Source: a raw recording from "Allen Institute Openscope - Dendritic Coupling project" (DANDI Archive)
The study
Awake, head-fixed mice, free to run on a wheel, watch habituated Gabor-patch sequences and natural movies, whose patterns are violated in later sessions. A dual-beam two-photon mesoscope images two depths of visual cortex at once, to compare apical dendrites with cell bodies.

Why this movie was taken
It is one of many sessions, not chosen for what it shows; this one has no violations. Male mouse 690226 (Cux2-CreERT2;Camk2a-tTA;Ai93, 125 days), lateromedial visual area. GCaMP6f in layer 2/3 pyramidal neurons brightens as calcium rises with activity. Left: nominal 42 um, aimed at apical dendrites (may include upper somata). Right: nominal 171 um, aimed at cell bodies. Bright cells can ghost at the same spot in the other panel (crosstalk). Blank screen 0-9.9 s, then 'rotate' Gabor sequences to 50.1 s (four 0.3 s images plus 0.3 s blank, every 1.5 s). Recorded running speed is 12-37 cm/s (2.5 s means). 160 frames, about 0.32 s each (3 raw frames averaged), so single images are barely resolved. Authors motion-corrected and denoised; contrast fixed separately per panel, gamma 0.7. Scale not recorded; orientation may be rotated or mirrored.

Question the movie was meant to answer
How does activity at each depth behave during blank screen and regular sequences, and does dendrite-soma coupling depend on how well input matches predictions?

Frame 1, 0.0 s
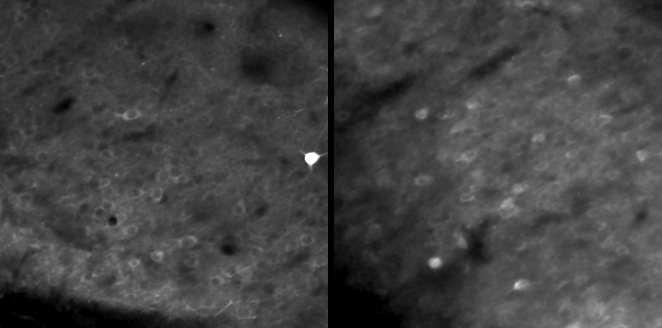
Excitatory layer 2/3 neurons of a higher visual area are being read out at two depths through GCaMP6f, which brightens when spikes or dendritic events let calcium in. Each pyramidal cell generally receives feedforward visual input on its basal and perisomatic dendrites, and much of its feedback on the apical tuft near the pia. In predictive-processing models, comparing the two streams signals mismatch; this session, with no violations, supplies the matched-input side of that comparison.

The shallow plane is not purely dendritic: dozens of somata appear as rings, because the sensor is largely kept out of the nucleus, set among fine neuropil and a few short processes. Its signal will therefore mix tuft and upper layer 2 cell bodies, and soma-dendrite pairs cannot be traced by eye. Unlabelled blood vessels leave dark gaps and shadows at both depths.

The mouse faces a blank screen while running. What running alone does here is uncertain: excitatory cells in primary visual cortex barely responded to it in darkness (PMC5030095), and across visual areas the sign of its effect without a stimulus varied (PMC8967903). In the deep plane a minority of somata stand out from diffuse neuropil, but one frame cannot separate active cells from strong expressers. The same holds for the very bright shallow cell, filled across its nucleus with stubby processes: it may overexpress the sensor, be unhealthy, or be firing intensely.

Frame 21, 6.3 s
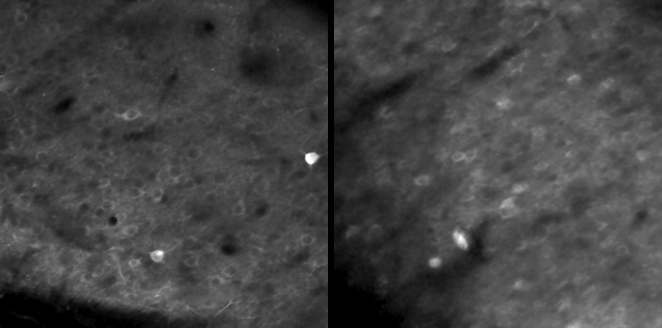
With nothing on the screen, the circuit produces sparse, unsynchronised activity, so these calcium events come from ongoing inputs, probably locomotor state, arousal and recurrent drive, rather than image onsets. In the deep plane several somata brighten at 0.9 s and another peaks at 1.9 s. Most fade within a second or two, consistent with short spike bursts and GCaMP6f decay. The neuron beside the vessel shadow goes quiet, then fires again at 6.3 s. Its round, filled neighbour drifts slowly dimmer with a slight rise near 3.2 s, so weak activity and strong expression cannot yet be told apart.

In the shallow plane one soma brightens by 2.2 s and stays elevated, suggesting repeated firing. Near 4.1 s, long branched dendrites light up at two distant sites and largely fade by 5.4 s, as a third, weaker set appears at the opposite lateral margin. Whole-branch calcium could come from backpropagating bursts or local dendritic spikes; their parent somata cannot be identified here.

The very bright shallow cell falls to about a third of its signal by 3.2-3.5 s and recovers by 4.4 s, so it is not static: its calcium fluctuates strongly, though overexpression remains possible.

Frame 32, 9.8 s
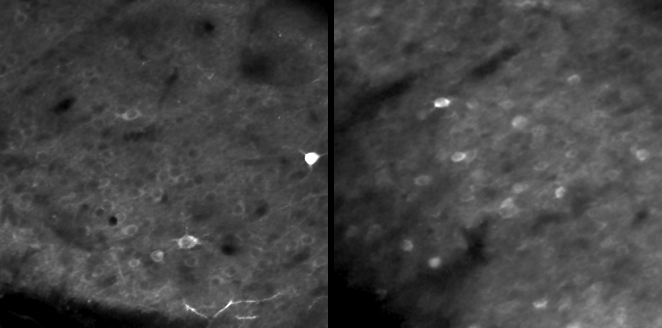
With the screen still blank, active layer 2/3 cells keep replacing one another instead of firing together, consistent with independent bursts on ongoing synaptic drive during running. In the deep plane, one neuron brightens at 6.9 s, climbs to a peak at 8.2-8.5 s and is decaying by 9.1 s. A second rise before the first clears suggests repeated bursts whose calcium adds up. At its peak the nuclear gap disappears, then the ring returns, so a filled look alone need not mean unhealthy expression. The vessel-side neuron fires a smaller second burst at 7.2 s and nears background by about 8.8 s, while others fire briefly, including a new one at 9.8 s.

In the shallow plane, the soma that stayed elevated earlier saturates from 6.9 to 8.5 s and is dim by 9.8 s, the strongest sustained firing at that depth apart from the very bright cell. Shallow dendrites flash faster: a long branch at 6.9 s is gone by 7.6 s. The branched dendrite at the tissue edge is weak at 7.6 s and strong at 9.8 s, when a nearby soma and its proximal dendrites also brighten. That soma was quiet during the weaker event, so they may belong to different cells.

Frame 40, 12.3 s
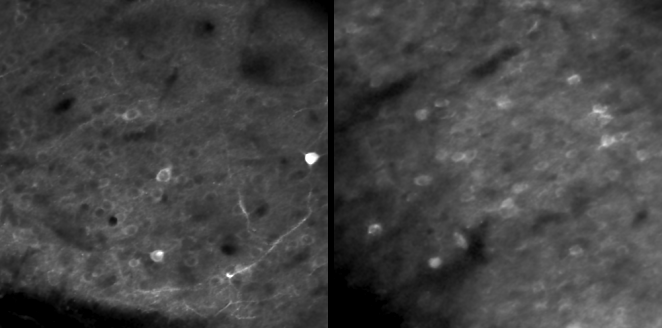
The visual drive has now switched from blank to Gabor sequences (from 9.9 s), yet the network answers with another sparse turnover of active cells, not a population-wide surge. In the deep plane, the previously brightest neuron fades over about 1-2 s. The vessel-side neuron fires again, peaking near 11.0 s, and a cell by the upper vessel is bright at 10.7-11.0 s. Neither has visibly re-brightened by 12.3 s, about one 1.5 s cycle later, when a different group lights up. So reliable locking to one image is not evident, though two sequences are too few to exclude selectivity.

In the shallow plane, the soma that fired through 7-8 s has dimmed, then flares again with several dendrites by 10.7 s. It did the same under the blank screen, so the sequences need not have triggered it. The dendrites largely fade by 11.3 s while the soma stays bright, probably because thin processes clear calcium faster. This suggests a burst invading its dendrites, but where it began is unresolved. By 12.0 s, long dendrites light up from a bright branch point, as they did at 6.9 s, probably a strong dendritic event; its parent soma is not identifiable.

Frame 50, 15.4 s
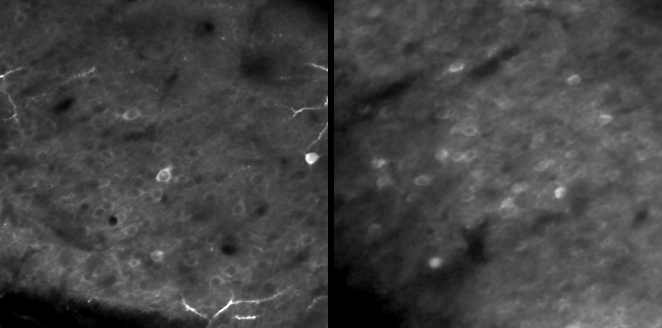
The network keeps passing activity between small groups of layer 2/3 neurons through the next few sequences. In the deep plane, the strongest event is in a neuron far from the vessel shadow, which peaks at 13.9 s and decays over more than a second. Elsewhere, one cell flares at 12.9 s and is largely dim by 13.9 s, a close neighbour peaks around 13.2 s, and another, with a clear dark nucleus, lights up at 14.5 s. These successive peaks suggest that nearby cells receive different effective drive. A cell near the central vessel shadow instead builds from 13.9 s and stays bright at 15.4 s, probably through repeated spiking. The vessel-side neuron fades without re-brightening over two further cycles, which weakens the case for locking to every sequence.

In the shallow plane, the branched dendrite at the tissue edge flashes at 12.9 s, fades, then rebuilds from 14.5 s to a strong event at 15.4 s. Dendrites at both lateral margins are bright then too, without a deep somatic surge, although the deep neuropil had brightened by about 4% at 14.5-15.1 s. Shared input could explain this, but so could coincident bursts in cells whose somata lie outside these planes.

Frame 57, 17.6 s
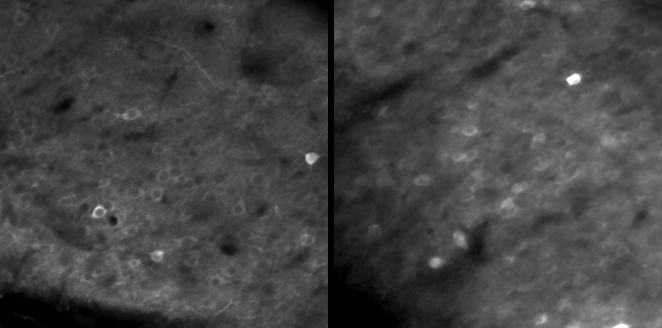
One deep-plane neuron now produces one of the strongest somatic events so far, matching the burst at 8.2 s. It is a dim ring through 16.4 s, saturates the display by 17.0 s and is only slightly weaker at 17.6 s. So abrupt a rise suggests a high-frequency burst. It falls late in one sequence, but earlier repeats drew no comparable response, so image identity alone cannot explain it. The long-building cell by the central vessel fades by 17.0 s, while the vessel-side neuron flickers at 16.7 s and re-brightens at 17.3-17.6 s, several cycles after its last strong peak.

In the shallow plane, the edge and lateral dendrites dim together by 16.1 s. Their parallel decay fits a near-simultaneous event but does not identify shared input. Two somata then take turns, at 16.1-16.4 s and 17.6 s. A thin dendrite emerges from 17.0 s, near the position above the bursting deep cell. It could be that cell's apical branch, but no continuous link is visible, and crosstalk may contribute to a faint spot beside it.

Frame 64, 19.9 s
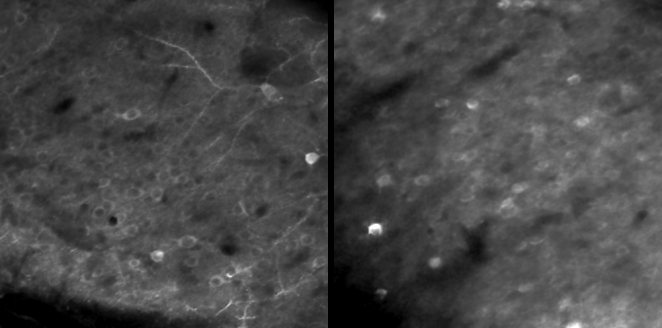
The shallow plane now enters its most widespread dendritic episode so far, and diffuse neuropil brightens with it at both depths. Edge dendrites light up strongly at 19.2 s. Longer branches join at 19.5-19.9 s, just as the first bright segments dim. Dendritic spikes travel in milliseconds, so this slow recruitment more likely reflects successive events, perhaps in several cells, than one spreading wave. Background signal across nearly the whole field climbs by about 8% in each plane by 19.9 s, which fits many fine axons and dendrites becoming active together; in primary visual cortex such neuropil signals stay coherent over at least 200 µm (PMC5519560). Shared feedback or arousal input could drive it, but that is a guess, and a small brain movement in depth could contribute.

The earlier link between the thin upper dendrite and the bursting deep cell looks weaker: the dendrite brightens most at 19.9 s, after that cell has decayed to a ring. It instead runs toward a shallow soma that brightens with it and is probably its parent.

In the deep plane, two cells flare at 18.0 s and mostly fade by 19.2 s. Another, rising at 18.3 s, stays bright for over a second, and a lateral neuron bursts from 19.5 s. The vessel-side neuron falls silent by 18.9 s.

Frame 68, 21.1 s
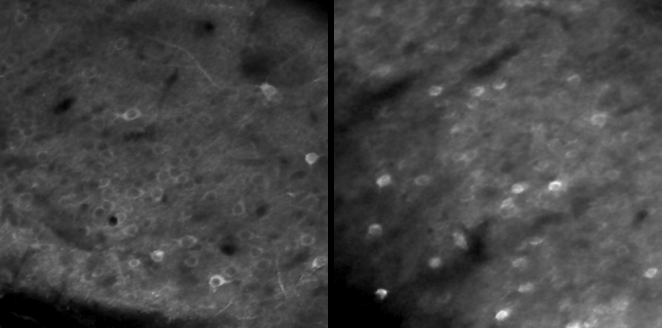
The deep layer 2/3 population now reaches its broadest co-activation so far, just as the shallow dendritic episode and the field-wide neuropil rise die away. After single-cell bursts at 20.2-20.5 s, several scattered deep somata, including the vessel-side neuron, begin brightening at 20.8 s, and about ten or more are bright together by 21.1 s. They remain a minority. Neuropil is still about 7-8% above its usual level at both depths at 20.2 s, then falls quickly in the shallow plane and more slowly in the deep one. That makes a shared change in state or network drive the likelier setting, and mean running speed also drops, from 21 to 12 cm/s, around this time. The co-activation falls within the sequence starting near 20.4 s, so images may contribute, but no similar surge appeared in earlier repeats.

The order does not show dendrites driving these somata: signals within one neuron travel in milliseconds, whereas the shallow branches peaked about a second earlier and probably include other cells.

Two shallow somata flare at 20.2 s. One fades quickly; the other stays bright, with a proximal dendrite, suggesting continued firing. The long upper dendrite fades while its presumed parent soma remains bright, again fitting faster calcium clearance in thin processes.

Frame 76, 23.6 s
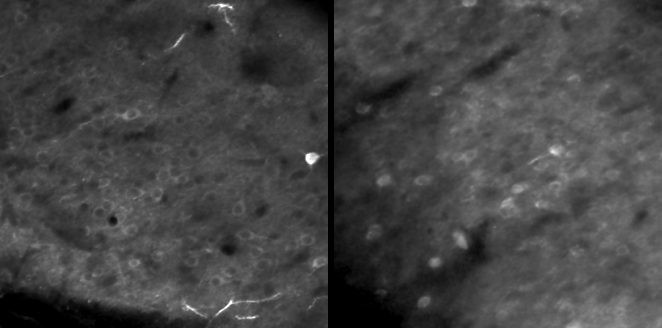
The deep population's co-activation outlasts its first members: many of the cells bright at 21.1 s dim, others join, and about as many or more are active at 21.7-22.1 s before layer 2/3 returns to staggered bursts by 22.4 s. Turnover across more than a second suggests a spell of raised excitability instead of one synchronous volley. One deep neuron peaks at 21.4 s and stays bright through 22.4 s, probably from continued spiking. The vessel-side neuron peaks at 22.4-22.7 s, and another cell flares briefly at 22.7 s. The spell spans the boundary between sequences near 21.9 s and then thins, which weakens a simple image-locked explanation.

By 23.3 s a different deep soma has lit up together with an attached dendrite, the clearest soma-dendrite pairing in this plane so far. A burst invading the dendrite would explain it, but the onset order is unresolved.

In the shallow plane, the very bright cell intensifies at 22.4 s, supporting real calcium fluctuations. Branches at opposite edges then light up by 23.3 s and strengthen by 23.6 s. Their onset appears to precede the next sequence, near 23.4 s, so that sequence's first image probably did not trigger them; shared feedback or arousal input remains possible, as do coincident bursts.

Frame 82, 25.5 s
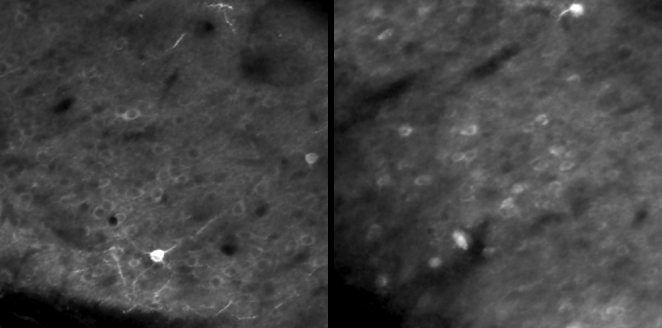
The shallow plane now gives its clearest view of one upper layer 2 neuron firing together with its dendrites. Its soma rises only modestly by 25.2 s, then saturates by 25.5 s with a long attached dendrite, probably a strong burst invading the arbor. A branched process beside it was already brightening by 24.9 s. Intracellular signals travel in milliseconds, so this lead implies a separate earlier event, either weaker dendritic activity in the same cell or another neuron's firing. The faint deep spot at the matching position is probably crosstalk.

In the deep plane, several neighbours fire in relay from 24.3 to 25.2 s, while the paired soma outlasts its attached dendrite, again fitting faster calcium clearance in thin processes. Another deep cell and its process flare by 24.9 s and intensify, and the vessel-side neuron rises at 25.2-25.5 s.

The opposite-edge branches fade together by 24.6 s, and the upper ones partly re-brighten by 25.5 s. Their stronger event at 23.6 s came while the deep bursting cell almost beneath them was quiet, arguing against that cell as their parent.

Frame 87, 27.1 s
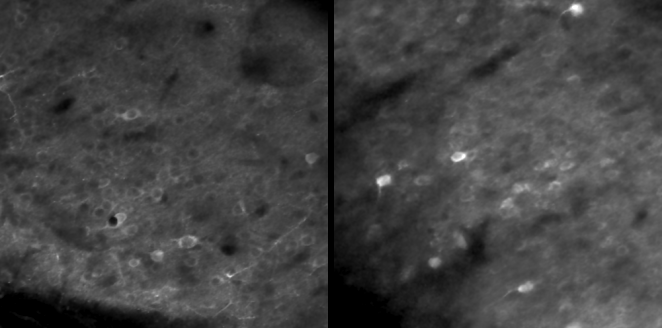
An upper layer 2 neuron beside a small dark vessel profile now gives the fullest view yet of activity shared by a soma and its arbor. Soma and dendrites brighten together at 25.8 s and peak at 26.2 s. At 26.5 s the long branch is already falling while the soma is still near saturation, and by 26.8 s the branch is gone while the soma remains a raised ring. The simultaneous rise across the soma, one long branch and several short ones fits a strong burst backpropagating through the arbor, but 0.32 s sampling cannot exclude a dendritic start. A second shallow soma brightening at 26.8-27.1 s shows only short processes, probably reflecting fewer spikes, though its longer branches may lie out of plane.

Branches at one lateral margin, the same arbor that lit up near 4 s, flash at 26.2-26.5 s, just before and after the next sequence starts, without a matching deep surge; the dendrites at the tissue edge stay quiet this time.

In the deep plane, the vessel-side neuron fades by 26.5-26.8 s. Three others with visible or nearby processes take over: one builds from 26.2 s, one flares at 26.8 s and one at 27.1 s. The cell that flared at 24.9 s is still saturated, suggesting sustained firing.

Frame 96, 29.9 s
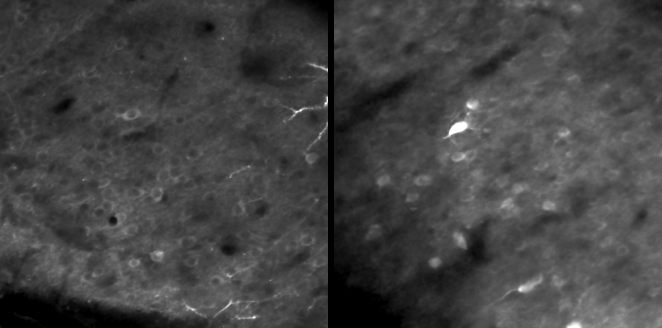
A deep-plane neuron now produces one of the strongest bursts so far. Its soma and process are only faint at 29.0 s, then very bright at 29.6-29.9 s, suggesting that a modest early rise gave way to high-frequency firing that carried calcium into the proximal dendrites. A neighbour peaks earlier, at 27.7-28.0 s, with its own process, and has decayed to a ring by 29.6 s. Two other cells peak near 28.4 s, and the vessel-side neuron re-brightens only at 29.9 s, so staggered firing continues across sequence starts near 27.9 and 29.4 s.

Shallow dendrites are mostly quiet until several branches at one lateral margin light up together by 28.7-29.0 s, before the next sequence. They dip at 29.3 s and peak again, more strongly, at 29.9 s, so this is at least two events in a tuft whose trunk lies outside the field. Dendrites at the tissue edge join strongly at 29.9 s, almost above a deep soma that was bright by 29.6 s. They could belong to that cell, but no continuous link is visible.

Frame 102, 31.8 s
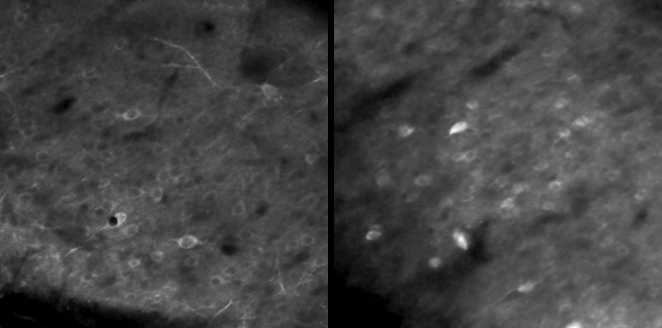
Shallow dendritic activity now passes between separate sites, consistent with different neurons or branches bursting in turn. The branches at one lateral margin mostly fade by 30.6 s, just as those at the opposite margin appear. The latter peak near 30.9 s, but their rise precedes the sequence starting then. The tissue-edge dendrites stay strong through 30.9 s, then decline to baseline by 31.8 s. The deep soma almost beneath them was bright before they peaked, dims only partway, and brightens again at 31.8 s with the dendrites silent. Overlap in time therefore does little for that pairing.

In the deep plane, the strongly bursting neuron decays slowly, losing its proximal process before its soma. The vessel-side neuron climbs to a peak at 30.9-31.2 s. Two close neighbours peak in succession, at 30.3 and 30.9 s, and another cell brightens with a curved process by 31.2 s, so even adjacent cells remain staggered.

By 31.8 s, late in the sequence, at least two shallow somata and a long upper branch light up while deep firing carries on among other cells. Their near-coincidence could reflect shared input or chance.

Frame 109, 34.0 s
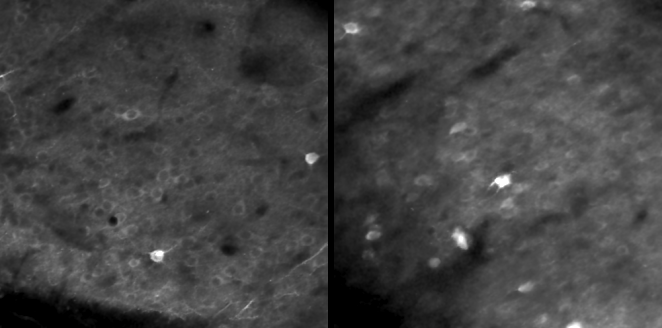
A deep-plane neuron now fires in two distinct bouts. Its soma and processes brighten from 32.1 s, just before the sequence starting near 32.4 s, and climb by 32.8 s. They dip by 33.4 s, then saturate at 34.0 s with two proximal dendrites clearly filled. The second rise is under way by 33.7 s, in the inter-sequence blank, so the next sequence's first image did not start it; a late response to the preceding images or recurrent drive is possible. The vessel-side neuron decays over about 1.5 s and fires again only at 34.0 s.

In the shallow plane, the long upper branch is nearly gone by 32.8 s, while a nearby soma that lit up with it fades more slowly and is still raised at 33.4 s, consistent with one cell whose thin branch clears first. The very bright margin soma of the opening frames, which had sunk to near background, flares again from 33.1 s and saturates by 33.4 s with thin processes; the soma that burst at 25.5 s follows by 33.7 s. The margin soma's long thin process has largely faded by 33.7 s while its soma stays bright. Its return from near background implies that its earlier brightness was largely activity. Tissue-edge dendrites flash weakly by 33.4 s and fade by 34.0 s. Neither depth shows a population-wide surge, so regular input still leaves activity sparse and staggered.

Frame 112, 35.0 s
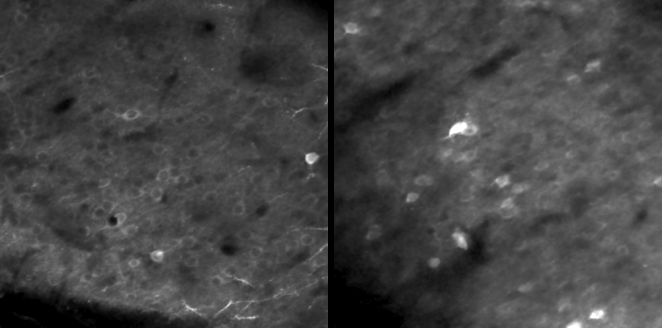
Shallow dendrites now enter another multi-site episode, recruited over about 0.6 s within the sequence that began near 33.9 s. Branches at one lateral margin light up at 34.4 s and strengthen by 34.7 s, when a tissue-edge segment joins. Several long edge branches are strong by 35.0 s, while those at the opposite margin have faded. Such stepwise onset again suggests successive bursts in different cells, perhaps under shared input, rather than one propagating event.

In the deep plane, a crescent-shaped neuron steady through 34.4 s brightens at 34.7 s and saturates with a process by 35.0 s, probably through accelerating firing. Its touching ring-shaped neighbour brightens only at 35.0 s, though optical spillover may contribute. The two-bout neuron loses its processes before its soma, and the vessel-side neuron dims slowly.

A deep soma almost beneath the edge dendrites was already saturated at 34.0 s, when those dendrites were weak, while an adjacent soma flares with them at 35.0 s. This weakens a simple pairing with the first cell and offers another candidate.

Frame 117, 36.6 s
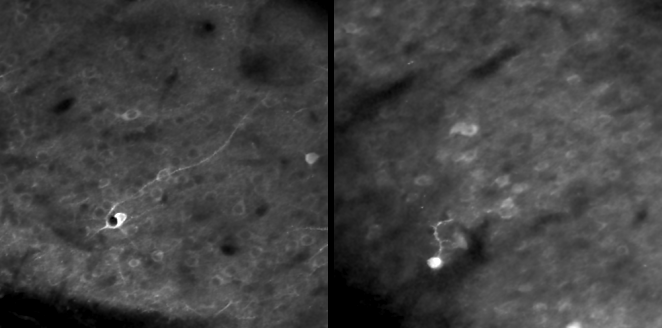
A round, filled deep-plane neuron, which had only dimmed slowly with slight ripples until now, activates along with its dendrites. Its soma and a crooked, branching process brighten together from 35.3-35.6 s to about 36.2 s, then the soma holds. That gradual climb probably reflects sustained firing, not one burst, while the vessel-side neuron beside it fades.

In the shallow plane, the upper layer 2 neuron next to the small vessel profile rises briefly at 35.3 s and subsides. By 36.6 s, late in the sequence that began near 35.4 s, it saturates with its long dendrite, apparently repeating its burst near 26 s. The branch is already faint at 36.2 s, but onset order remains unresolved.

The tissue-edge dendrites peak around 35.3 s, one frame after the newer candidate soma, which is falling but still well above its baseline at 35.6 s, when the dendrites remain strong. Within one cell the thin process would usually fade first, so the order speaks mildly against that pairing without excluding it. The crescent-shaped cell and its touching neighbour decay over about a second.

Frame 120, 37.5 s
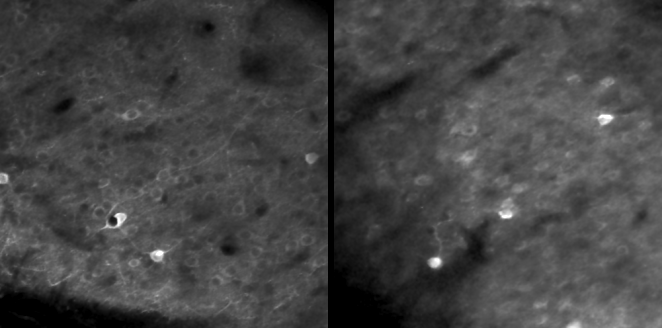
Layer 2/3 activity passes to new cells at both depths as the sequence starting near 36.9 s begins. In the shallow plane, the upper layer 2 neuron beside the small vessel profile loses its long branch to near background by 37.2 s, while its soma stays bright. Faster dendritic clearance fits, although continued somatic firing that reaches the distal branch only weakly could add to the contrast. A margin soma brightens at 36.9-37.2 s, and another flares by 37.5 s with short processes.

In the deep plane, one soma of a touching pair brightens from 36.9 s and holds, while a distant cell rises at 37.2 s and saturates by 37.5 s. Their onsets fall near the first images, so a visual contribution is possible, but so few cells respond that chance or recurrent drive remains an alternative. The round, filled neuron's crooked process now fades before its soma, while the vessel-side neuron falls to background.

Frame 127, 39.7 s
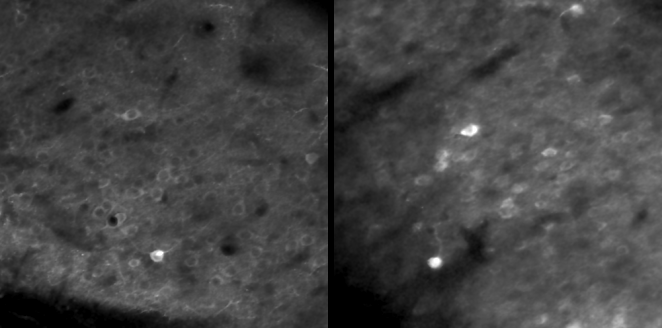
Layer 2/3 activity keeps turning over from cell to cell as one sequence ends and the next begins near 38.4 s. In the deep plane, the distant neuron that flared at 37.5 s decays by 39.1 s. Two previously dim somata rise together at 38.4 s: one saturates by 39.1 s and holds, with a thin process, while the other fades by 39.7 s. Their onset is too close to the first image to separate a fast visual response from drive in the preceding blank.

In the shallow plane, the long branch of the neuron by the small vessel profile re-brightens at 37.8 s, supporting renewed bursting rather than passive somatic decay. A soma along that branch peaks only at 38.4 s, as the branch fades, so it is the less likely parent.

Shallow dendrites at one tissue edge flash by 39.1 s and fade, whereas a deep soma almost beneath them lights up only at 39.7 s. That lag is too long for one shared spike burst, so separate events or different cells are likelier.

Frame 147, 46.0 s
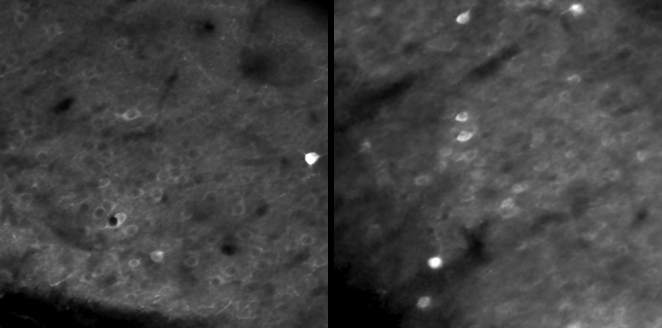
The upper layer 2 neuron beside the small vessel profile bursts again, its soma and long branch bright together at 40.7-41.0 s, midway through a sequence. The branch is back near baseline by 41.6 s, so this cell repeatedly engages its arbor, but not on every cycle.

By 41.9-42.2 s dendrites at one lateral margin and, more weakly, at the tissue edge are bright together, then mostly fade by 42.9 s. The very bright shallow soma at that margin is dim then. It flares partway at 43.5 s, dips at 44.1-44.4 s and saturates only from 45.1 to 46.0 s, with short processes of its own but those branches almost silent. It is therefore probably not their parent; a matching deep spot follows it at about 5% of its brightness, as crosstalk would.

In the deep plane, three close neighbours take turns: the earlier-bright cell decays, a second lights up at 43.8 and 46.0 s, and a third saturates at 45.1 s. The second cell's two peaks fall at different points in the sequence, weakening image locking. The round, filled neuron's crooked process brightens again at 43.8 s, supporting renewed firing. The vessel-side neuron rises from 41.0 s and peaks at 41.9 s, when a distant deep cell also saturates.

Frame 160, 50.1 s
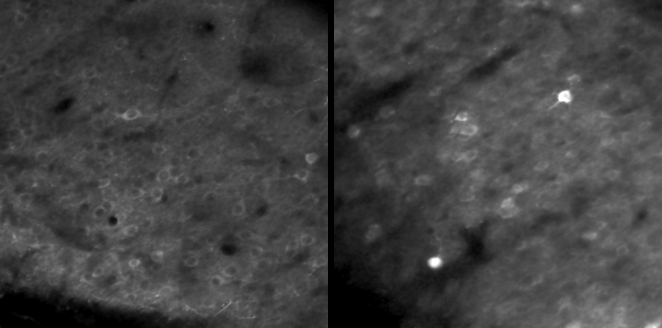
Regular Gabor input continues to produce sparse, staggered layer 2/3 activity. A deep neuron that was a faint ring at 47.3 s brightens with a proximal process to a first peak at 48.5 s, falls by about half at 49.2 s, just after the sequence starting near 48.9 s, then saturates by 49.8 s. Two bouts fit better than one accelerating burst. The first began before that sequence, so its images did not start it; the second began partway through and could include a response to them, though earlier repeats drew nothing similar. Among the close neighbours, the cell that saturated at 45.1 s fades by 46.6 s, the one touching it peaks at 47.3 s, and another re-brightens at 50.1 s, while the crescent-shaped cell stays quiet.

In the shallow plane, several edge dendrites are strong at 47.3-47.9 s and back near baseline by 48.8 s, without a matching deep surge. A ring-shaped soma right beside the very bright cell then rises from 48.2 s together with a long dendrite and a second, shorter process. They climb together until 49.5-49.8 s; by 50.1 s the long dendrite is nearly gone while the soma is still raised, again as expected if thin processes clear calcium first. The very bright cell only keeps fading, so it is not the parent.

Neither blank nor sequences dictate who fires when, as far as the eye can tell. Some somata clearly share activity with attached dendrites, but without violations this recording cannot show whether prediction changes that coupling.

